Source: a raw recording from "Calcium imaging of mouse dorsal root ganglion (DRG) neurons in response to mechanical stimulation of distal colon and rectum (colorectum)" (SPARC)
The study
The authors image DRGs ex vivo, still connected to the distal colon and rectum, to characterise how colorectal sensory neurons respond to mechanical stimuli (distension, mucosal shear) and chemical stimuli, and where these neurons lie among thoracolumbar and lumbosacral ganglia.

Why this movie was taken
It is one of many recordings across ganglia, animals and stimuli, not chosen for what it shows. L1 DRG, female mouse, 20.1 weeks, zymosan group. VGLUT2 sensory neurons express GCaMP6f (brighter when calcium rises); widefield. Stimulus, from the file name: fluid flow along the colorectal lining (mucosal shear); onset times not recorded. "Lyr1" is not explained. Only a small share of a ganglion's neurons serve the colon. Top: fluorescence as deposited, reduced in size. Bottom: same field, aligned, each spot's rise over baseline relative to its surroundings (black none, white 4%), lightly smoothed in space and time; it hides field-wide changes, and movement, focus shifts or debris can light it up; rings or crescents when tissue shifts are probably dust. 175 frames, 0 to 34.8 s, one in 12 of 2100 kept, so brief events can be missed. The record's frame rate and pixel size do not fit this file; scale unknown.

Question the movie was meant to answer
Do any neurons in this ganglion change their calcium signal during the recording with colorectal shear, and if so which and when?

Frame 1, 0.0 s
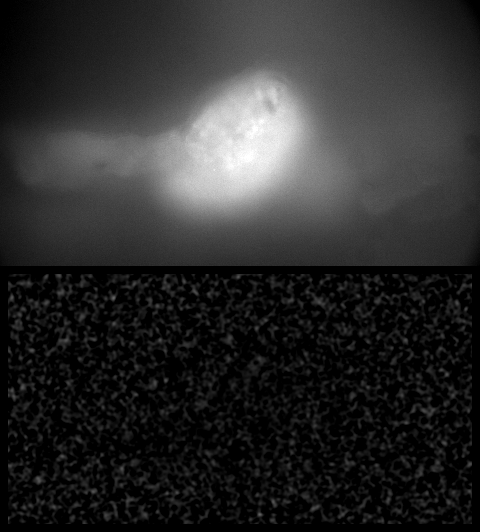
The L1 dorsal root ganglion packs the cell bodies of sensory neurons into the bright oval, and the dimmer cord leaving one side is probably their axons in a nerve or root. Each neuron sends one branch to the periphery and one to the spinal cord. A small share innervate the colon, where fluid flowing along the mucosa can deform their endings, open mechanically gated channels and trigger action potentials. Spikes that reach the soma open voltage-gated calcium channels; GCaMP6f in the VGLUT2 neurons binds the calcium entering and brightens, then dims as calcium is cleared. In a similar preparation single spikes could be told apart at up to 4 Hz [PMC6513768], so one or a few spikes should leave a transient well under a second long, and a burst a longer one. The experiment asks whether shear recruits any of these cells, in an animal from the zymosan group, a treatment used elsewhere to sensitise colorectal afferents.

At the start the ganglion appears to be at rest. Many somata glow with baseline GCaMP fluorescence, resolved as grains in the upper part of the ganglion and blurred elsewhere by out-of-focus tissue. That brightness reflects indicator content and cell density as well as calcium, so it does not identify active cells. The rise-over-baseline map shows only faint speckle, alike inside and outside the ganglion, so no neuron stands out yet. Steady firing already included in the baseline would be missed.

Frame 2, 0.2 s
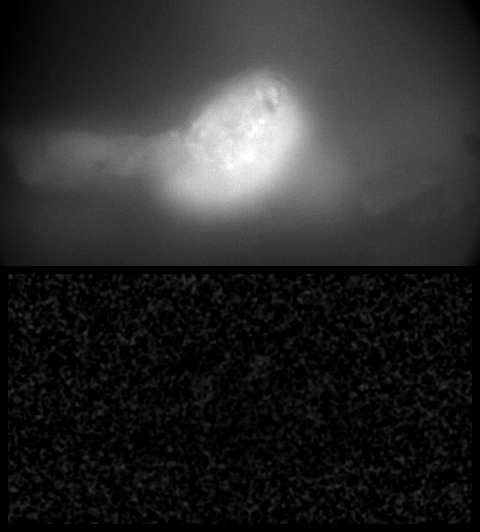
The ganglion still looks quiet: no sensory neuron shows a calcium rise that stands apart from the noise, and the somata keep the same resting GCaMP brightness. The rise map contains only dim speckle that rearranges between the two moments, as camera noise would. Faint, diffuse patches lie over the upper ganglion near its dark pit and along the edge facing the nerve or root, but they are no brighter than the speckle outside the tissue and have no clear cell outline, so they do not count as responses; slight tissue movement against those contrasty edges could also produce them.

In other preparations GCaMP6f brightens within tens to hundreds of milliseconds of a spike burst, so 0.2 s could catch the start of a strong response, but a few spikes in a neuron could stay below this noise. Because shear onset is unknown, the quiet may simply precede the stimulus.

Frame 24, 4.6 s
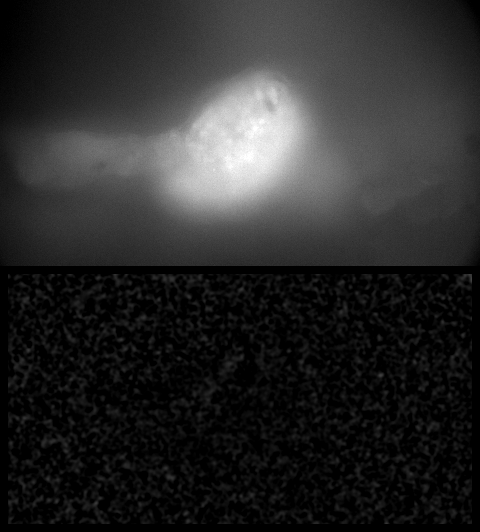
The ganglion stays quiet through these four and a half seconds: no sensory neuron shows a calcium rise that holds its place and outlasts the noise, and the resolved somata keep their resting GCaMP brightness. The only structured signal is a faint, diffuse band that flickers between the dark pit and the upper edge of the ganglion on the nerve side, where it lies now. It has no cell outline and is about as weak as the speckle outside the tissue. A soma that had fired should light up as a fixed, cell-sized spot and fade in place within about a second, so slight drift or a focus shift of the ganglion is the likelier cause.

Either shear has not begun, or it has not driven any visible neuron hard enough to detect. Sparse spiking, or activity in blurred deeper cells, could still be hidden.

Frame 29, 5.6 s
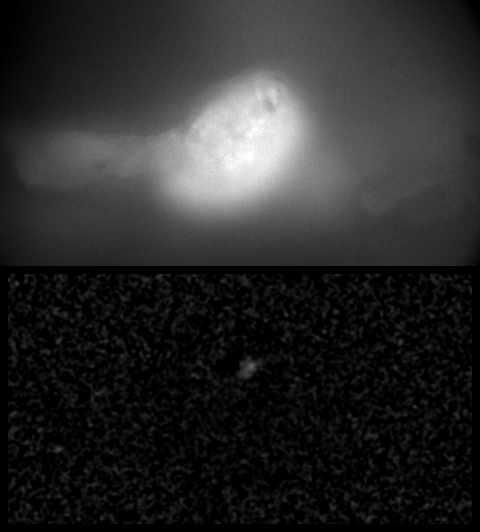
The ganglion is moved as a whole, and this brings up its first signal clearly above the noise, which is therefore unlikely to be a neuron firing. Beside the dark pit, on its nerve side, a compact patch first shows faintly at about 5.4 s and brightens to roughly 1.5% by 5.6 s, just as the ganglion makes a small sudden shift, only about one hundredth of a soma's width. A neuron starting to fire could look similar, as calcium entering its soma loads GCaMP6f within a few hundred milliseconds, and a deeper cell would appear blurred.

The surroundings point to movement. This spot sat below its baseline until about 5.2 s, while tissue immediately toward the nerve was slightly raised; the two have now swapped. The patch is also broader than the resolved somata. A mechanical disturbance reaching the ganglion at this moment could mean that flow has just been switched on, which is a guess. The patch itself should not be counted as a shear response.

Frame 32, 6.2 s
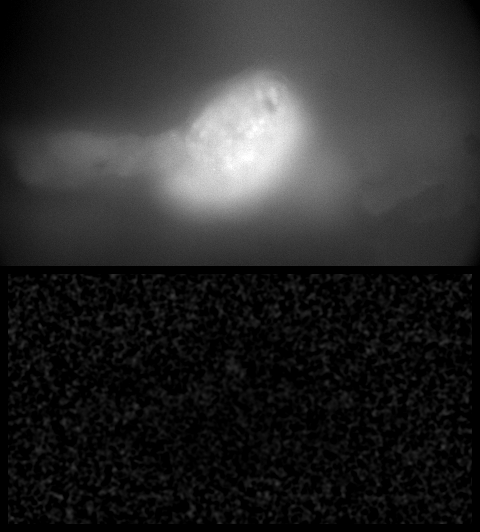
The ganglion has begun to shift back and forth, and the patch beside the dark pit now looks more like tissue movement than a neuron firing. It peaks at about 5.8 s, dims by 6.0 s and has sunk into the noise by 6.2 s, leaving a faint glow slightly toward the nerve, the side that was raised before the patch appeared. A soma clearing calcium would dim in place; this back-and-forth exchange fits a moving edge, and the ganglion's own position steps one way by 6.0 s and back by 6.2 s.

A small spot at the lower edge of the nerve or root, far from the cell bodies, rises and falls with the patch, strongest at 5.6 and 5.8 s and lost by 6.2 s, which also suggests that the tissue moved as a whole. The fast fade alone does not exclude a neuron, since GCaMP6f can decay within a few hundred milliseconds after a few spikes. No neuron has yet responded convincingly. Fluid starting to flow could be nudging the preparation, but that is a guess.

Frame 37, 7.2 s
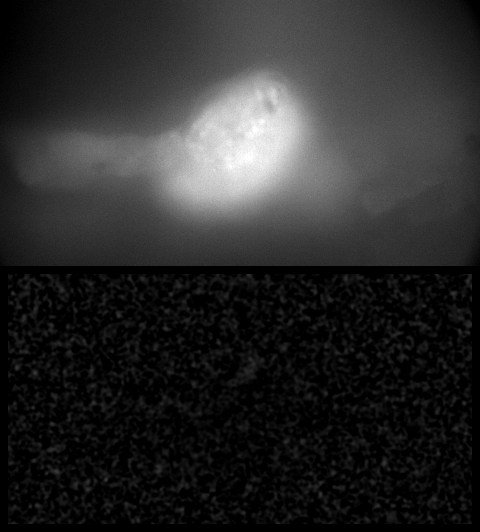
A sensory neuron in the body of the ganglion may have just fired briefly. A compact, soma-sized spot appears at 6.8 s, holds its place more weakly at 7.0 s and is gone by 7.2 s, brightening by about 1% over its surroundings and clearly above the noise at that place. An abrupt rise and a fade in place within about half a second is what GCaMP6f should show when one or a few spikes let calcium into a soma and it is cleared. It is a single short event so far, so it needs to recur there before it counts.

The ganglion meanwhile keeps rocking slightly. Tissue just nerve-side of the dark pit gives a short streak at 6.6 s, then falls back while a fainter patch appears closer to the nerve at 6.8 and 7.0 s; by 7.2 s the glow is back near the streak's position as a weak crescent. This exchange between neighbouring positions, along with the elongated shape, strengthens the movement reading of the earlier patch. The candidate soma does not swap brightness with a neighbour in this way. Pulsing flow could drive the rocking, but that is a guess.

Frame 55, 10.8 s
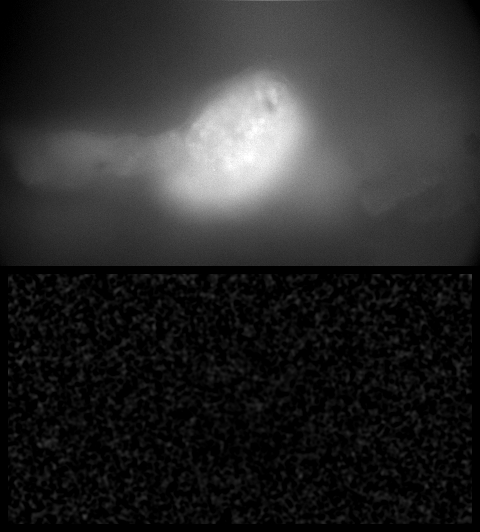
The candidate neuron in the body of the ganglion fires again: its spot returns in the same place at 10.4 s and is fading by 10.8 s, after more than three quiet seconds. Recurring at one fixed, soma-sized place is what separate small groups of spikes in one cell would give, each admitting calcium that GCaMP6f reports and the cell then clears. The rise is again only about 1%, so a few spikes at most are likely, and the cell is still a candidate.

The tissue on the nerve side of the dark pit also brightens repeatedly, but there movement is the better explanation. An elongated patch stands above the noise at 7.8 s, weakens through 8.4 and 9.0 s, is lost by 9.6 s, returns at 10.2 s and is gone again by 10.8 s. It is streak-shaped rather than soma-shaped, tissue beside it goes dark when it brightens, and the ganglion keeps trembling to and fro throughout. The trembling has been regular since about 5.6 s, which would suit pulsing flow; if so, the neuron is firing during the stimulus, but the onset itself is not recorded.

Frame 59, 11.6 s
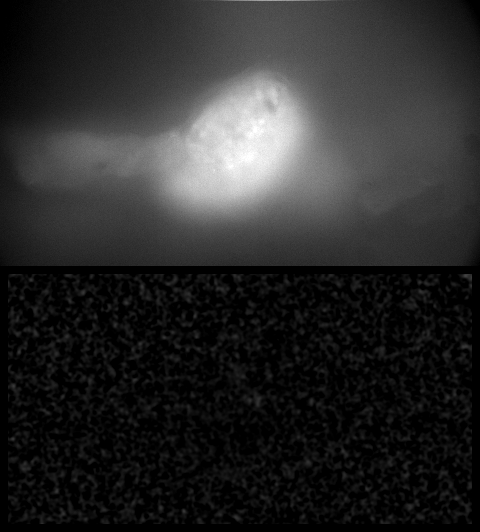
The same neuron in the body of the ganglion begins to brighten once more. A small glow shows there at 11.4 and 11.6 s, less than a second after its last transient faded, at or next to the place that lit at 6.8 s and 10.4 s. Each sighting is weak, but repeated return to this site, among the resolved somata and away from the streaks near the dark pit, makes debris or noise less likely than a cell firing a few spikes at a time, with GCaMP6f binding the calcium each group admits.

The tissue near the dark pit regains a faint, diffuse glow at about the same time, and a weak patch near the far end of the nerve or root shows at 10.8 and 11.0 s, then is lost, so the ganglion is still moving. The pit-edge glow spreads and wanders, whereas the soma stays put. A firing soma should now brighten further or fade in place. The response is not yet proven to be driven by shear.

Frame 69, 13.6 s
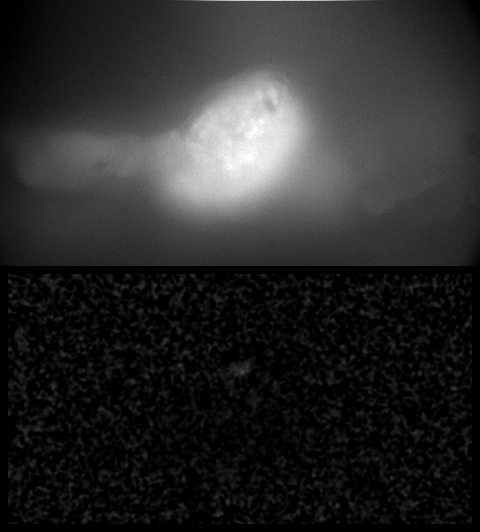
The neuron in the body of the ganglion fires its clearest transient so far: it brightens to about 1.5% at 12.0 s, holds its place at 12.2 s, dims to a trace by 12.6 s and is lost by 13.0 s. Rising quickly and fading in place over less than a second is what GCaMP6f should show as spike-driven calcium enters a soma and is cleared. With the transients at 6.8 s and 10.4 s, this is its third, so it is probably a real, intermittently firing cell. The glow is slightly broader and offset this time, so a neighbouring cell or process may contribute.

The tissue on the nerve side of the dark pit brightens at 12.6 s, weakens through 13.0 and 13.2 s, and returns at 13.6 s as a broad, slanted streak bordered by darkened tissue, which still favours rocking or refocusing over repeated bursts. The neuron's transients do not follow the back-and-forth movement, so the two are unlikely to be phases of one displacement. All three transients fall within the period of trembling; if that marks flow, they could be a shear response, but spontaneous firing would look the same.

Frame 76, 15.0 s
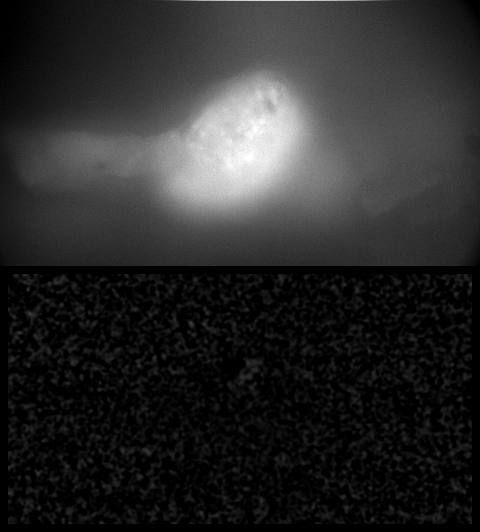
The ganglion is still shifting or refocusing slightly, and no sensory neuron gives a clear new calcium transient. The glow on the nerve side of the dark pit weakens at 13.8 s, returns as a slanted streak at 14.0 s, stays faint from 14.4 to 14.8 s and strengthens again by 15.0 s. It has not returned to quite the same place: the streak now lies nearer the pit, and tissue that was bright at 13.6 s has fallen below its surroundings.

Calcium clearance in a firing soma would dim that cell back toward baseline without passing brightness to its neighbour, so this paired gain and loss weakens any reading of the pit edge as neuronal. The neuron in the body of the ganglion stays silent here apart from a trace at 13.8 s that does not clear the noise. Its pattern is thus short transients separated by seconds of quiet, as expected from sparse firing, although the trembling continues unchanged. If the trembling reflects flow, the flow is not driving it continuously.

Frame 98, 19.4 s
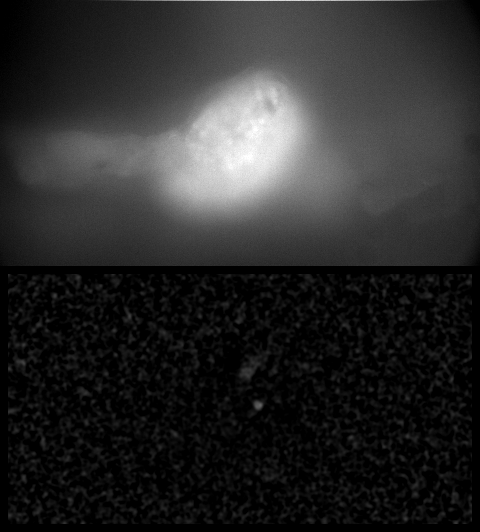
The neuron in the body of the ganglion fires two more bursts, its strongest so far. The compact, round, soma-sized spot, well away from the dark pit, jumps up at 15.4 s, peaks near 2% at 15.8 s and is fading by 16.2 s; it jumps up again at 19.0 s and is still bright at 19.4 s. Each rise is abrupt and each burst lasts longer than the transient at 6.8 s, so several spikes probably add up: calcium loads GCaMP6f faster than it is cleared, then the cell recovers within about a second. This is now its fifth event at essentially one place, too regular in position for passing debris.

The streak beside the pit is almost absent at 15.8 s, so the spot appears without it; the streak returns faintly by 18.0 s and strengthens by 19.4 s beside darkened tissue, still fitting tissue shift. The neuron's events come between 1.5 and 4 s apart, with silence between, as in an intermittent or rapidly adapting cell. In other work mucosal afferents are silent at rest and answer light stroking with brief bursts [PMC6288476]. Shear-driven firing is therefore possible, but spontaneous firing is not excluded.

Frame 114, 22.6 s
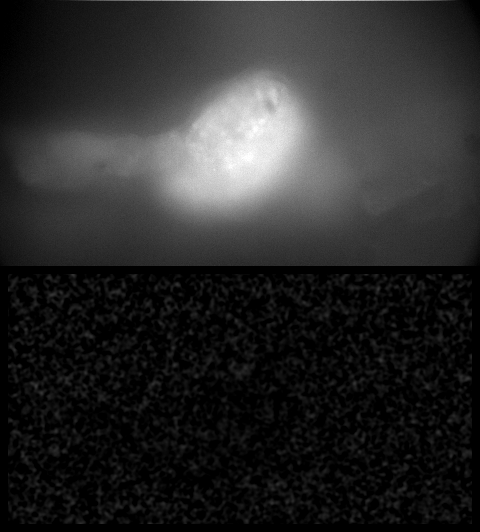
The neuron in the body of the ganglion clears its calcium and falls silent. Its spot is still bright at 19.6 s, is a trace by 20.0 s and does not return in the moments sampled up to 22.6 s. Each of its last two bursts held for most of a second and then faded in place, which fits a few spikes whose calcium is quickly cleared, not sustained drive. In other work, slowly adapting mechanosensitive afferents keep firing while a stimulus lasts, and a cell like that should have left a plateau here. The tremor of the ganglion goes on without it; if that tremor marks continuing flow, the neuron may have adapted, or it may simply be pausing.

The tissue beside the dark pit glows again at 20.4 s next to a darkened patch, forms a weak ring at 21.6 s, then fades to a trace by 22.6 s. A filled soma should light up as a disc, so the ring strengthens the shift or dust reading. No other neuron joins in: one cell is active, and its link to shear remains unproven.

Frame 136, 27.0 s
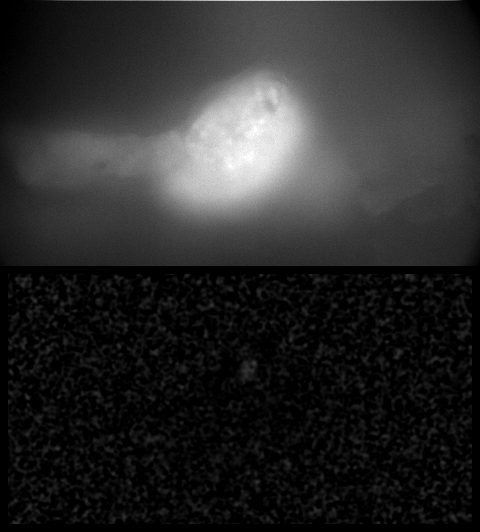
The tissue on the nerve side of the dark pit stays weakly raised, and the active neuron in the ganglion body remains silent. A trace beside the pit at 23.4 and 24.0 s becomes a distinct patch at 24.8 s, weakens at 25.6 s and is still there at 26.2 and 27.0 s, in almost the same place. A neuron firing repeatedly could hold GCaMP6f partly filled like this, but the patch is broader than the resolved somata and uneven, with a darker hole near one edge, and tissue toward the nerve is darkened at 24.8 and 27.0 s.

The steadiness is also not new. On average this edge has sat slightly above its baseline ever since the ganglion began to tremble at about 5.6 s, and its moment-to-moment brightness changes with the tremor, opposite in sign to the tissue toward the nerve. A displaced tissue edge therefore explains it better than firing. The neuron's silence while the trembling continues suggests adaptation or a pause, if the trembling reflects flow.

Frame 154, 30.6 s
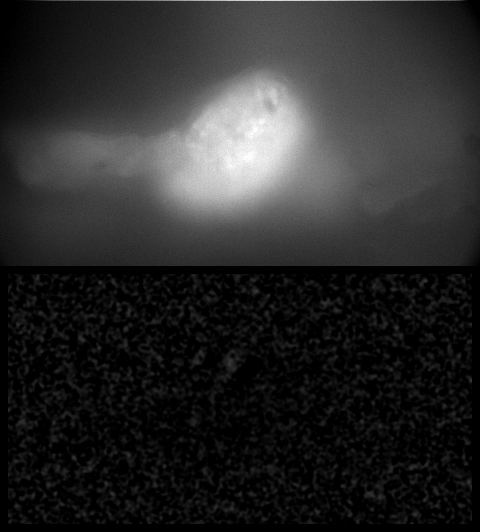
The ganglion stops trembling soon after 27 s, and the tissue beside the dark pit settles into a different state. The raised patch weakens by 27.6 s, and by 28.2 s it has sunk below its surroundings while tissue toward the nerve brightens. Both changes fade by 28.8 s, the darkening returns at 30.0 s, and by 30.6 s the same bright-dark pair is clear. A soma clearing calcium should dim toward its resting level; this place swings from raised to darkened as its neighbour gains, just as the movement ends, so it was tissue position and not sustained firing. The trembling began abruptly at about 5.6 s and ends here, which would suit about 22 s of pulsing flow being switched off, though no stimulus record confirms it.

A second faint patch at 30.6 s seems to lie just outside the ganglion's edge, where a soma is unlikely, so it also suits movement or debris. The neuron that fired between 6.8 and 19.4 s stays silent, as it did before the trembling began. That is compatible with a response that faded before the flow ended, but five irregular events are too few to exclude spontaneous firing.

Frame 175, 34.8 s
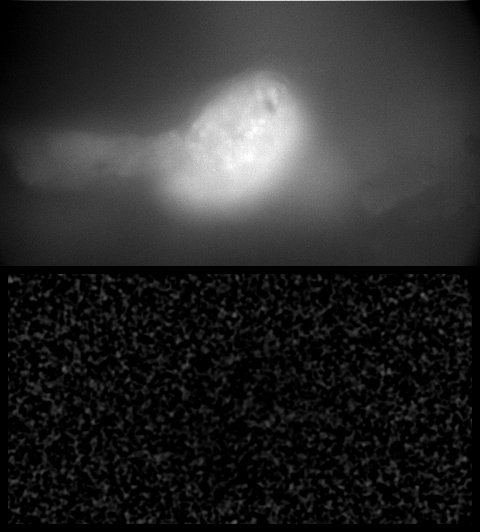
The ganglion ends the recording still and quiet, with no further firing visible. The bright patch nerve-side of the dark pit, with darkened tissue beside it, persists through 31.2 and 32.0 s, weakens by 32.8 s and is lost by 33.4 s. Brightness and darkening fade together, as expected if the tissue slowly settles; calcium leaving a firing soma would not explain the darkened neighbour. A fainter patch returns at 34.0 s, again next to darker tissue, so it needs no neuronal explanation. The stronger final speckle spans tissue and background alike, so it is noise, not widespread firing.

The neuron in the ganglion body does not fire again. It gave five brief transients between 6.8 and 19.4 s, all while the ganglion was trembling, and none before or after. If the trembling marks the flow, it is a probable, weak and early-fading shear response from a single visible cell; otherwise it is sparse spontaneous activity. So few responders would be unsurprising here: mucosal afferents make up only about 1 to 4% of mouse splanchnic colonic afferents [PMC6288476], the pathway serving thoracolumbar ganglia such as L1. Cells that are deep or fire very little could still be missed.

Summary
The L1 ganglion houses sensory somata whose endings lie in peripheral tissue, a small share in the colon. Mucosal flow can deform such endings and trigger spikes; calcium then enters the soma through voltage-gated channels and GCaMP6f brightens until it is cleared. Here most of the ganglion stayed at rest for 34.8 s, but one soma-sized spot in its body brightened briefly five times in essentially the same place: at 6.8, 10.4 to 10.8, 12.0, 15.4 to 16.0 and 19.0 to 19.6 s, by about 1 to 2% over its surroundings. The rises were abrupt and faded in place within about a second, as a neuron firing a few spikes should. It was silent before 6.8 s and after about 20 s. The whole ganglion shifted at about 5.6 s and then trembled regularly until about 27 s. Tissue nerve-side of the dark pit brightened repeatedly, moved with this tremor, exchanged brightness with its neighbour and sank below its surroundings when the tremor stopped, so it reports movement, not firing.

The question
Yes, one neuron very probably changes its calcium signal: the cell in the ganglion body, at the five times above. Its position is fixed, it is the size of the resolved somata, and its brightening does not follow the tremor. No strong, widespread or sustained recruitment is visible, and the activity beside the pit should not be counted. Whether shear caused the firing is less certain. Onset was not recorded, but the tremor probably marks the flow, from about 5.6 to 27 s: a second shear recording of this L1 ganglion shows the same tremor over the same period, and in an L6 shear recording from another animal several neurons switch on at about 6.3 s and fall back at about 28 s. All five transients lie inside that window, the first about a second after it opens. With only five events, chance cannot be excluded. Sparse, deep or brief firing, or steady firing included in the baseline, could be missed.

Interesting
1. The neuron fires in short bursts 1.5 to 4 s apart and falls silent about 7 s before the tremor ends. It could be a rapidly adapting mucosal afferent, since such cells are silent at rest and answer light stroking with brief bursts [PMC6288476], or a spontaneously active cell. Confidence is high that it fired, moderate that shear drove it. In a distension recording with the same layer label and in the other shear recording, it showed no comparable train; the other shear recording may have been focused at another depth. Repeated shear and no-flow trials on this cell, with flow logged, would test it.

2. The tissue beside the pit repeatedly exchanges brightness with its neighbour in step with the tremor. I am confident this is mostly not neuronal. Pulsing flow pulling on the preparation is the likely driver; colonic contractions are a less likely one. Recording flow and displacement together, then stopping flow, would separate them.

3. Only one visible cell responds, which suits L1. Mucosal afferents are about 1 to 4% of mouse splanchnic colonic afferents, against about 15 to 25% of pelvic ones, and muscular-mucosal afferents were not found in the splanchnic supply [PMC6288476]. Colonic retrograde tracing would show whether the active soma serves the colon, and depolarising with potassium at the end would show which of the silent cells can report activity.

